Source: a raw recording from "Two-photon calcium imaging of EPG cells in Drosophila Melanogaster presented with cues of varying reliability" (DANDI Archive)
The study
The authors image EPG neurons, the head-direction (compass) cells of the Drosophila central complex, to ask how cue reliability shapes the head-direction signal and how cues are combined and learned. EPG axons tile the protocerebral bridge, a row of glomeruli in which each half maps the full circle of directions.

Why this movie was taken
It is one of many recordings, not chosen for what it shows. A head-fixed adult female (fly 65, 60D05/GCaMP7f) walks on a ball while a bright stripe rotates in open loop, independent of her turns; stripe speed, direction and position are not in the file. GCaMP7f brightens with calcium, a proxy for activity. The bridge runs across the frame. Top: two-photon fluorescence, mean of 12 planes, so depth is lost. Bottom: same view, rise above each pixel's 20th percentile in the clip; leftover brain movement also shows there. 138 frames, 0 to 29.88 s, about 0.22 s apart, two volumes averaged per frame; rigid in-plane motion correction, smoothing, fixed contrast. Scale not recorded; view rotated, possibly mirrored. Cumulative ball heading (degrees): 0 at 0 s, 173 at 5 s, 327 at 10 s, 414 at 15 s, 433 at 20 s, 545 at 23 s, 426 at 25 s, 429 at 27 s.

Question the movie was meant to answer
Does EPG activity across the bridge change over time while the stripe rotates and the fly turns, and if so where and when?

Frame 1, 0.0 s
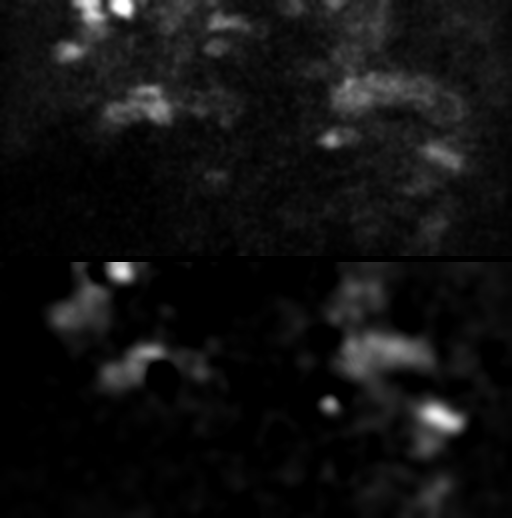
EPG neurons are the fly's compass cells. Each has dendrites in one wedge of the ellipsoid body and sends an axon to one glomerulus of the protocerebral bridge. In other work, local excitation and broad inhibition, relayed partly by bridge interneurons, hold activity in a single ellipsoid-body bump. Because each half of the bridge maps the full circle, that bump appears as two matched peaks, one per half. Turning signals push the peaks along the glomeruli, while visual ring neurons pin them to landmarks. Here the stripe ignores the fly's turns, so self-motion and vision can disagree, and the movie may show which moves the bump, though stripe position is unknown.

At this moment EPG axons are active in both halves: calcium is above baseline in a short cluster of glomeruli in one half and along a broader arc in the other, while the middle of the bridge is dim. That fits a paired bump, but a single frame cannot show that the two peaks match or encode a heading. The very bright compact spots off the bridge are probably EPG cell bodies or neurites. The sharp dark patch beside the shorter cluster's rise may reflect residual brain movement, so small local changes need caution.

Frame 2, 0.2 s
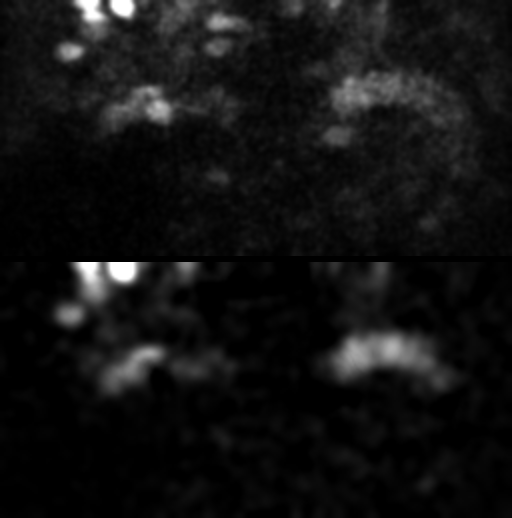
The compass activity essentially holds its place over this fifth of a second: EPG axons stay active in the same short cluster in one half of the bridge and the same broad arc in the other. The arc's rise above baseline looks somewhat stronger and reaches a little farther toward the lateral glomeruli, but one step cannot separate a real calcium increase from a shift in focus.

The abrupt change lies off the bridge. The intense bar beneath the arc vanishes and the compact spot near the arc's medial end dims, while other off-bridge spots brighten. Full loss of calcium signal this fast would be surprising, since GCaMP7f usually takes several hundred milliseconds to decay. More likely the brain moved in depth, which in-plane correction cannot remove, or the first volume was scanned at a different depth. The first frame's bar is therefore poor evidence of activity, and that frame makes a weak baseline for judging bump movement.

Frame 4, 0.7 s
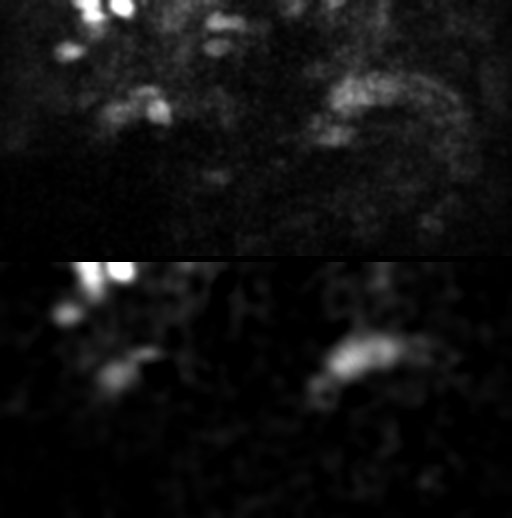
The compass bump appears to be starting to shift along the bridge. In the broad-arc half, EPG axons in the lateral glomeruli lose calcium over two successive steps, while activity concentrates medially and a weak new rise appears just beyond the arc's medial end. In the other half, the faint medial activity disappears and the peak settles in the more lateral glomeruli. Both peaks therefore move the same way along the bridge, by about one glomerulus (45° of the compass), as expected if one ellipsoid-body bump is rotating and each EPG cell carries its wedge's activity to its glomerulus. In other work, the two peaks sweep the two halves in parallel like windscreen wipers (PMC5440168).

Off-bridge spots barely move, so a sideways slide of the brain is unlikely, though a depth change could still reshape the weak signals. The loss over nearly half a second is compatible with GCaMP7f decay. The fly turns 106° in its first second, so turning signals are a strong candidate for this shift, although the bump moves much less than the fly; the stripe could contribute. The new medial rise borders a compact spot, so it may not all be bridge axons.

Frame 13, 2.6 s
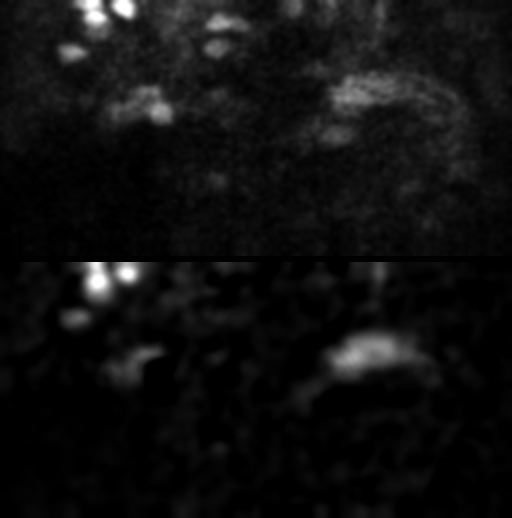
The compass bump drifts back the other way. From about 1.3 to 2.2 s, EPG activity in the short-cluster half moves from its lateral glomeruli to the medial end, while in the broad arc the faint medial tail fades and the peak spreads a little laterally. Both peaks again move in the same direction along the bridge, as expected if one ellipsoid-body bump is read out in both halves. The gradual handover suggests that neighbouring EPG cells are recruited as others fall silent. The shift noted at 0.7 s was therefore a brief excursion, not the start of steady rotation.

The displacement is small, less than a glomerulus. The fly turns back by 12° between 1 and 2 s, so bump and heading reverse together, but the bump moves by roughly 30°; something besides turning, perhaps the stripe, probably adds to it. From 2.2 to 2.6 s the arc's peak leans medially again as the fly resumes turning (56° between 2 and 3 s). At 2.6 s the short-cluster peak dims sharply, but nearby off-bridge spots shift and change shape too, so brain movement probably contributes to that loss.

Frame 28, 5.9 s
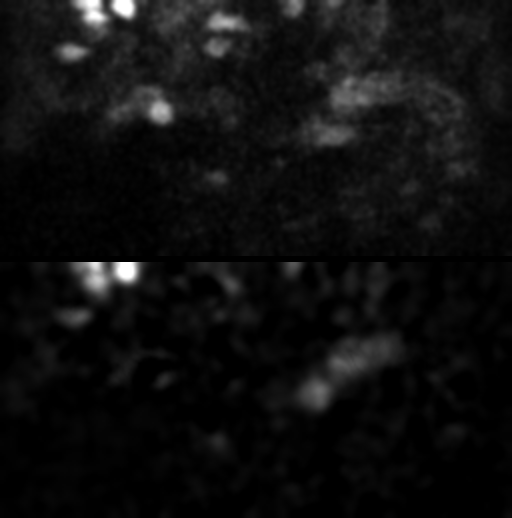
The compass bump mostly hovers until about 5.2 s, then steps along the bridge. EPG activity beyond the arc's medial end rises weakly from 3.1 to 4.4 s and fades again, while the short cluster stays weak for about two seconds before recovering near its earlier place by 5.2 s.

The fly's heading had advanced 173° by 5 s, close to half the ring, so a bump following turns alone at full gain should have crossed several glomeruli. Turning signals evidently did not set its position unopposed. Visual input may have opposed them, or their gain may be low.

From 5.2 to 5.9 s the arc dims and a patch at its medial side brightens, a shift of nearly two glomeruli, as the fly turns 64° between 5 and 6 s. Neighbouring EPG cells are probably taking over in the direction seen with the first fast turn. The short cluster nearly loses its peak. A matching peak should lie farther lateral in that half, but the tissue there is almost dark throughout, so its absence is not evidence against the step. The patch also touches a steadily bright bar, so a depth change could add to it.

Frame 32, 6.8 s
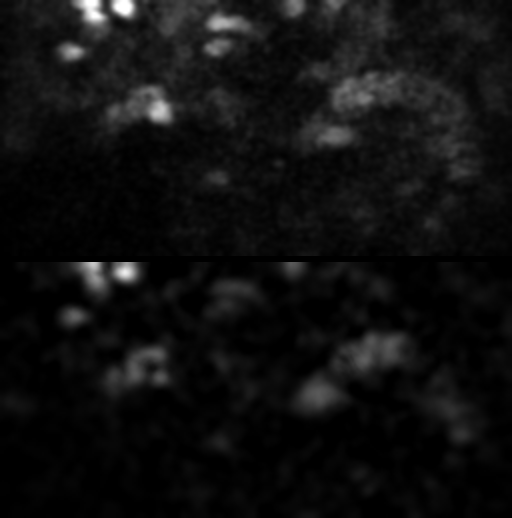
The compass bump stays on the medial side of the arc half, then starts to come back. EPG axons in the short-cluster half regain calcium, faintly and laterally at first, then across the cluster by 6.8 s. In the other half the main peak leans toward the medial side until about 6.3 s, then spreads back laterally along the arc.

The patch at the arc's medial end persists throughout and is at least as strong as the arc, so it is more than single-frame flicker. From 6.5 s, calcium also rises at the arc's far lateral end. Because each half maps the full circle, the two ends of that half represent nearby directions, so EPG cells in both ends may belong to a single focus at the edge of the map. With the arc still active, that edge focus may be competing with the main bump, perhaps because vision and turning signals disagree. That is a guess: a counterpart in the other half would fall at its lateral end, where the tissue is too dark to show one, and off-bridge spots also change, so a depth change could expose the lateral end and restore the cluster.

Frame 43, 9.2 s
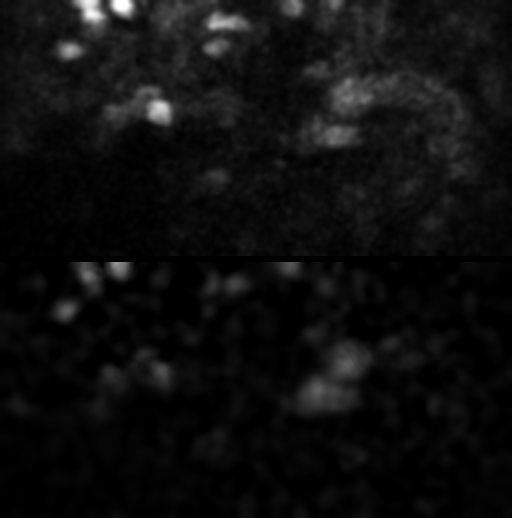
The compass bump first strengthens in place, then weakens and leans medially in the arc half. From 7.2 to 8.5 s, EPG axons hold two well-formed peaks, one per half. The patch at the arc's medial end and the rise at the far lateral end both weaken by about 7.4 to 7.9 s, but both return by 8.1 to 8.5 s, together. Since these two ends represent neighbouring directions, a weak focus at the edge of the map seems to persist beside the main bump, whose activity is now spread unusually widely.

At 8.7 s the short cluster loses most of its calcium rise and the arc halves its strength, and by 9.2 s the arc's lateral part is dim while its medial end and the patch are bright. This repeats the pattern at 5.9 s: the bump has moved more than a glomerulus in about 0.7 s, so EPG cells again appear to pass activity to medial neighbours. The fly turns 33° between 8 and 9 s, in the direction that accompanied the earlier steps. The other half shows only weak remnants, as expected if its peak has moved into the dark lateral glomeruli. A general drop in activity could contribute too.

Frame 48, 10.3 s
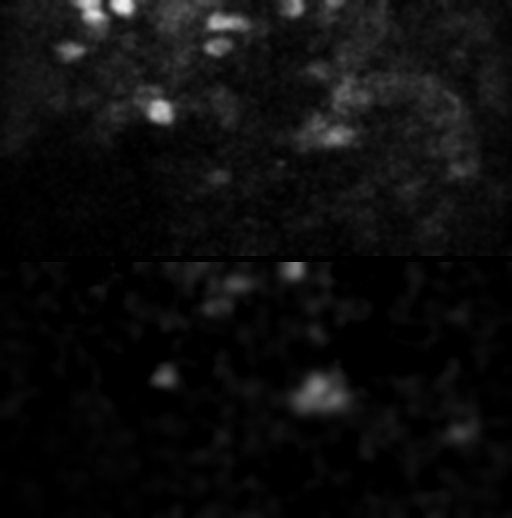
The compass bump now completes the medial step begun by 9.2 s in the arc half. EPG axons at the arc's medial end lose their calcium rise gradually until about 10 s, while the patch just beyond them stays active for over a second. From 9.4 s a weaker rise builds and persists at the arc's far lateral end. Because the two ends of one half represent neighbouring directions, a single bump crossing the end of the map would light both. This fits the 6.8 s pairing better than two competing foci.

The shift since 8.5 s is about 100°, or two glomeruli. The fly's heading has reached 327° by 10 s, so turning signals could be driving the step, although the fly has turned less than the bump. A same-direction shift in the other half should run laterally, into tissue that is too dark to image, so the empty cluster fits the step without confirming it. The compact spot left at the cluster's medial side is probably a neurite. Off-bridge spots near the cluster fade as it does, and they do so in another recording of this fly too, so they are probably cell bodies with similar tuning rather than a sign of depth drift.

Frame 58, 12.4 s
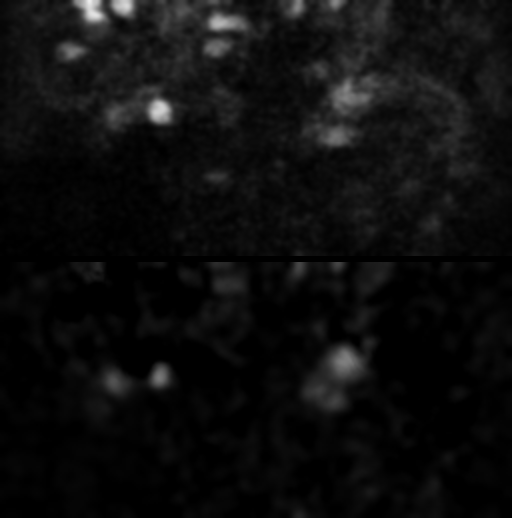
The compass bump now returns from the edge of the map, with both halves of the bridge agreeing. EPG axons in the patch beyond the arc's medial end stay active for about another second, while the far lateral end falls nearly silent by about 11 s. From 11.3 to 12.4 s, calcium rises at the arc's medial end and overtakes the fading patch. In the other half, a faint rise grows into a clear focus at the lateral edge of the visible cluster, as if the peak were re-entering from the dark lateral glomeruli. Both peaks therefore move the same way along the bridge, the reverse of the step at 9.2 to 10.3 s.

This return strengthens the reading of that step as a real bump excursion. The compact spot beside the cluster stays put throughout, as a neurite or cell body would.

The bump moves back about 50°, or one glomerulus, while heading changes little: it gains 15° by 11 s and loses 8° by 12 s. Turning alone therefore does not explain the reversal, though the small counter-turn is in the right direction; a push from the stripe is a likely addition.

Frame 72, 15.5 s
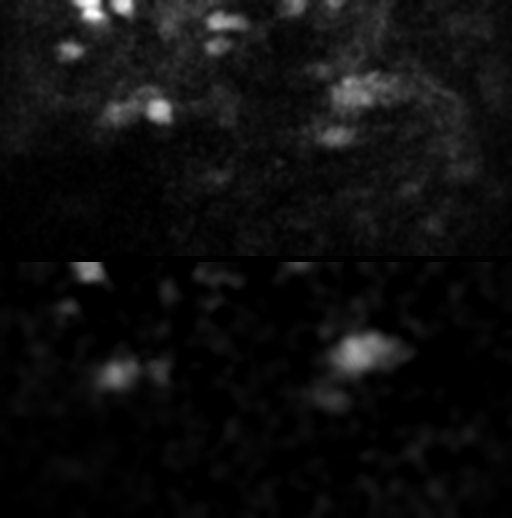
The compass bump pauses for about two seconds, then continues its return along the map. From 12.4 to 14.4 s, EPG axons keep a focus at the arc's medial end beside the still-active patch; a lateral extension at 12.9 s does not last. By 15.0 to 15.5 s, calcium spreads laterally along the arc while the patch fades, and the focus in the other half becomes stronger and broader toward the midline. Both peaks again move the same way, probably as neighbouring EPG cells take over within one rotating ellipsoid-body bump.

The shift is about a glomerulus at most. Heading increased over both 5 to 10 s and 10 to 15 s, yet the bump stepped one way and then came back, so net turning alone does not explain its path. The stripe may be pulling it, but this cannot be tested here. An off-bridge spot also brightens at 12.9 s and again from 15.0 s, when the arc looks broadest, so a depth change may exaggerate the lateral spread.

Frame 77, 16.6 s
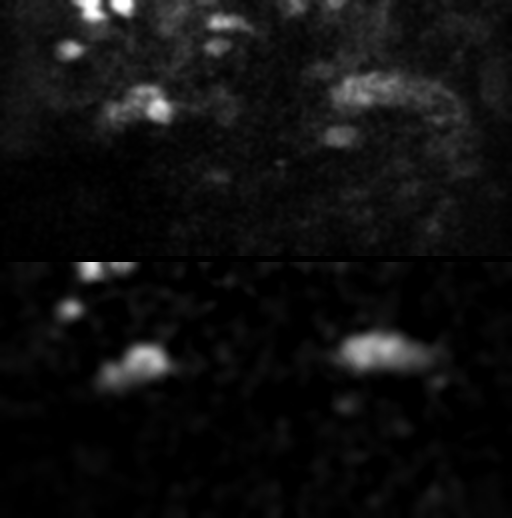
The compass bump keeps moving along the bridge, in the clearest paired shift so far. In the short-cluster half, EPG axons nearer the midline gain calcium steadily from 15.7 s and become the brightest part by 16.6 s, while the lateral glomeruli stay active. In the other half, activity extends laterally along the arc as the medial edge recedes and the patch beyond it loses its rise. Both peaks thus move the same way, with overlap that suggests neighbouring EPG cells are recruited before the earlier ones fall silent; slow GCaMP7f decay also broadens the peaks.

The shift is about 50°, slightly more than a glomerulus. The fly, which had been turning one way, turns back by 29° between 15 and 16 s, so bump and heading again go together, in the sense expected from the earlier steps. The bump moves farther than the fly, so the stripe may push the same way. Several off-bridge spots hold their places, arguing against sideways drift. One near the cluster brightens along with it, as a cell body with the same tuning would, though a depth change may add to the gain there.

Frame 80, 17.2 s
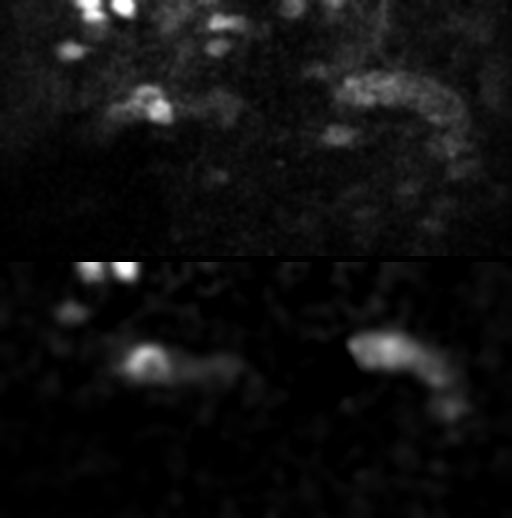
The compass bump keeps moving in the same direction, and both halves of the bridge now show a falling trailing edge and a rising leading edge. In the short-cluster half, EPG axons in the lateral glomeruli lose calcium, mostly from 17.0 s, and their rise is much reduced by 17.2 s, while a faint new rise reaches toward the midline. In the arc half, the medial edge falls silent and activity extends around the bend to the lateral end, faintly at 17.0 s and clearly by 17.2 s.

The strongest foci move less than these edges, so the bump is reshaping as well as shifting, by about a glomerulus overall, probably because newly recruited EPG cells are still weakly active. Local excitation ahead and inhibition behind could produce this handover. The fly's counter-turn has ended, with heading changing by only a few degrees from 16 to 18 s, so continued movement points to the stripe or to network settling. The off-bridge spot near the cluster dims, so a depth change may contribute to the lateral loss there, but it would not readily explain matched shifts in both halves.

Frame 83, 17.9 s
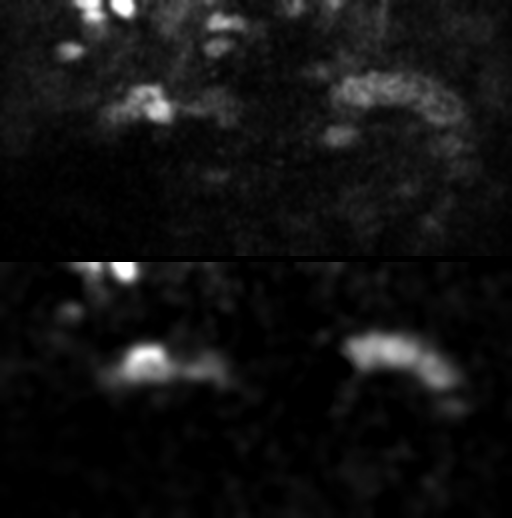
The compass bump broadens more than it travels. In both halves, EPG axons on its leading side gain calcium: in the short-cluster half the faint rise toward the midline strengthens by 17.4 s and persists, and in the arc half activity fills in along the bend by 17.7 to 17.9 s. The trailing side does not withdraw further: the arc's medial end is already nearly silent, but the middle of the arc stays active. The main focus near the midline side of the short cluster stays put and brightens by 17.9 s, and a faint lateral rise returns there.

EPG cells ahead of the bump are therefore being recruited while those already active keep firing, perhaps because visual and turning inputs are pulling it unequally; slow GCaMP7f decay alone would not brighten the old focus. Heading is almost steady, so this strengthening does not need fast turning. The arc's far lateral end fades by 17.9 s, so the extension seen there at 17.2 s was not sustained. Most off-bridge spots hold their places, but a depth change could still add to the weak lateral rise.

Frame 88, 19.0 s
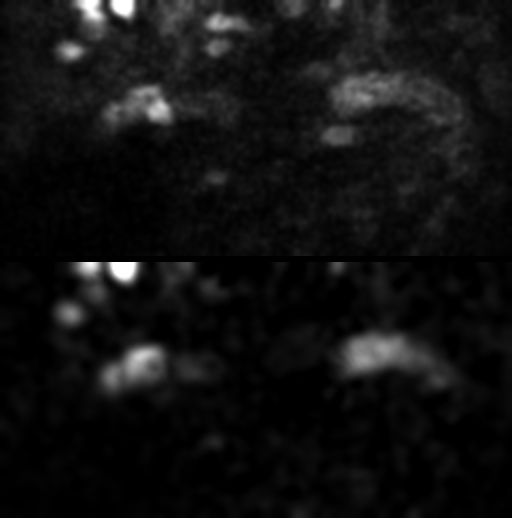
The compass bump gives up its advance and slips back along the bridge, in both halves together. In the short-cluster half, EPG axons reaching toward the midline lose calcium gradually, unevenly at 18.5 s and mostly by 19.0 s, while the lateral glomeruli strengthen into a distinct shoulder. In the arc half, activity along the bend thins and the remaining rise gathers toward the medial end. The lateral rise at 17.9 s, which I thought might be a depth effect, was therefore more likely the start of this reversal.

The main foci barely move, so the EPG cells at the bump's core keep firing while its flanks exchange activity, a shift of somewhat less than a glomerulus. The newly recruited cells probably lost out to inhibition. The fly resumes turning in its original direction, slowly at first (12° between 18 and 19 s), which is the sense that earlier moved the bump this way. If the stripe turns steadily one way, turning signals are the likelier cause of the reversal. The off-bridge spot beside the cluster brightens too, as a similarly tuned cell body would, though a depth change may enhance the shoulder.

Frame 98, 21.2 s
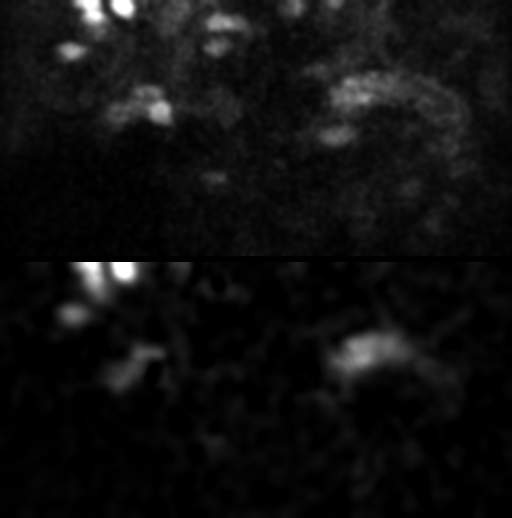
The compass bump holds its slipped-back position for about 1.5 s, then retreats further. Until 20.5 s, EPG axons keep both peaks, and the weak extensions toward the midline and along the bend only flicker. By 20.7 to 21.2 s, activity along the arc's bend fades and gathers at the medial end. The short cluster loses calcium too, most on its midline side, leaving a faint lateral remnant. Both halves are thus losing the same flank, as expected if the bump moves back along the map, though no clear new lateral focus appears.

The arc stays strong while the cluster nearly disappears, as at 9.2 s, so a drop in EPG activity everywhere is unlikely. Heading gains 112° between 20 and 23 s, as fast as during that earlier step in the same direction, so turning signals are again plausible drivers; the stripe could contribute. A dark notch beside the cluster's still-bright compact spot suggests that brain movement exaggerates the loss there.

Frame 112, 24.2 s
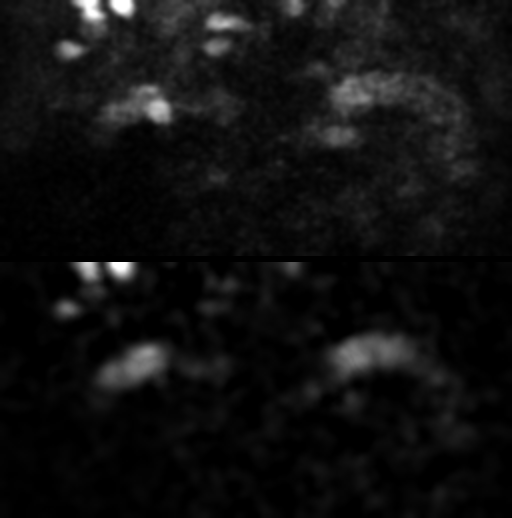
The compass bump makes a short medial excursion in the arc half and comes back, again in step with the fly's turning. Until 22.2 s, EPG axons hold the arc's medial end, while the short cluster recovers partly and dims again. From 22.7 to 23.8 s, the arc's calcium rise weakens and stretches into the patch beyond its medial end, with a faint rise at the far lateral end by 23.3 s, the neighbouring directions on the ring; the cluster fades to a faint, mostly lateral remnant. By 24.2 s that stretch has largely gone, activity again reaches along the bend, and the cluster is strong, especially toward the midline.

Heading climbs 95° between 21 and 23 s, then falls 38° by 24 s and faster after that, so bump and heading reverse at about the same time. This is strong evidence that turning signals move the bump, though the shift of about a glomerulus suggests low gain or visual opposition. The stripe could still contribute. The cluster's abrupt recovery comes as nearby off-bridge spots dim and shift, so brain movement may exaggerate it.

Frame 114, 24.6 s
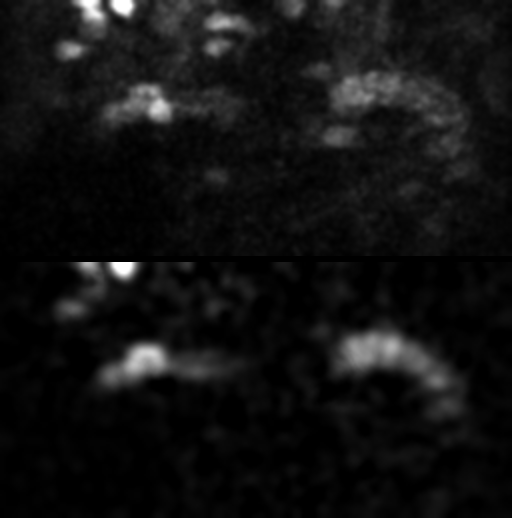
The compass bump advances quickly in the direction it took up by 24.2 s, and both halves of the bridge agree. In the short-cluster half, EPG axons at the midline side become the brightest part, and a rise reaching toward the midline strengthens by 24.4 s and persists. In the arc half, activity fills the bend by 24.4 s and reaches the lateral end by 24.6 s. The old foci stay active and mostly brighten, so the bump grows and broadens at its leading side rather than moving as a fixed shape, much as at 17.9 s. Newly excited EPG cells have probably not yet silenced those behind them.

The fly turns back by 81° between 24 and 25 s, which is about 35°, or nearly a glomerulus, in this interval, and the bump's centre advances by about one glomerulus. That match supports turning signals as the driver, and faster turning could also raise EPG activity. The stripe may contribute. Off-bridge spots largely hold position and some dim, so sideways drift or general brightening is unlikely to explain the paired extension.

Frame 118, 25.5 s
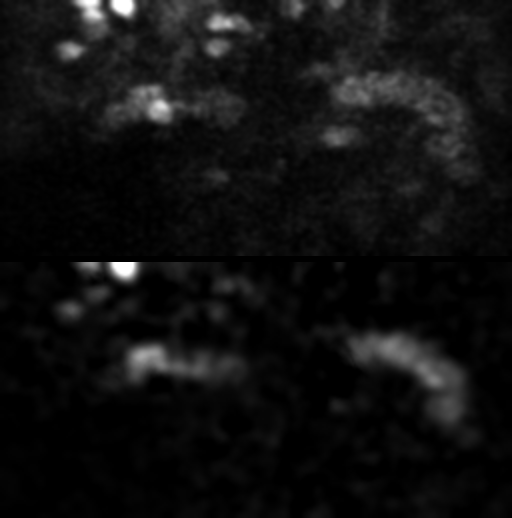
The compass bump now travels rather than just broadening, because its trailing side falls silent while its leading side grows. In the short-cluster half, EPG axons in the lateral glomeruli lose calcium from 24.9 s, recover slightly at 25.3 s, and are nearly silent by 25.5 s, while the rise toward the midline holds. In the arc half, the medial end falls in step: it dims from 24.9 s, recovers briefly at 25.3 s and is nearly silent by 25.5 s, as activity spreads around the bend and to the lateral end. EPG cells recruited by 24.6 s have probably begun to suppress those behind them through broad inhibition, although GCaMP7f decay delays the visible loss.

The main foci are also weaker, with activity spread over several glomeruli. The bump's centre has moved almost a glomerulus further while the fly finishes its fast counter-turn; heading stops changing at about 25 s, so movement after that could be delayed calcium from the turn or a continuing pull from the stripe. Off-bridge spots mostly hold their places, so matched shifts in both halves are unlikely to be brain movement.

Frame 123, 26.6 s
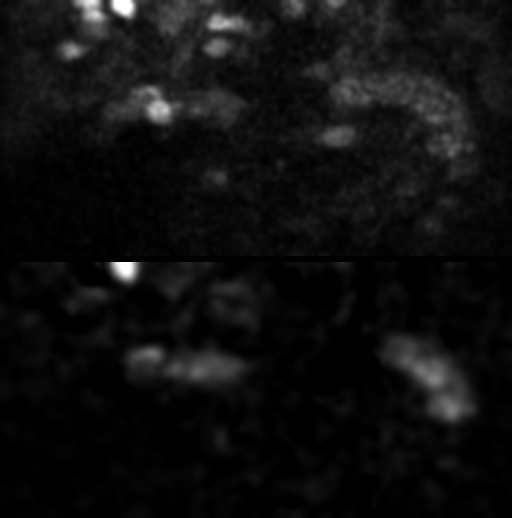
The compass bump keeps travelling in the same direction, fastest until about 26.0 s and more slowly after that. In the arc half, EPG axons at the medial end lose their calcium rise by 26.0 s, and activity settles along the bend and at the lateral end, which is a distinct focus by 26.6 s. In the short-cluster half, the old focus dims while the glomeruli toward the midline brighten by 26.0 s and stay active, now about as strong as the old focus. This is the bump's farthest sustained advance in this direction so far.

Slow GCaMP7f decay could explain the fading trailing side, but not the growth ahead. My suggestion that this was delayed calcium from the earlier turn is therefore weaker. With heading changing only 3° net from 25 to 27 s, the stripe is probably pulling the bump, though brief cancelling turns or continued network settling remain possible. Off-bridge spots near the cluster fade, so a depth change may exaggerate the old focus's dimming.

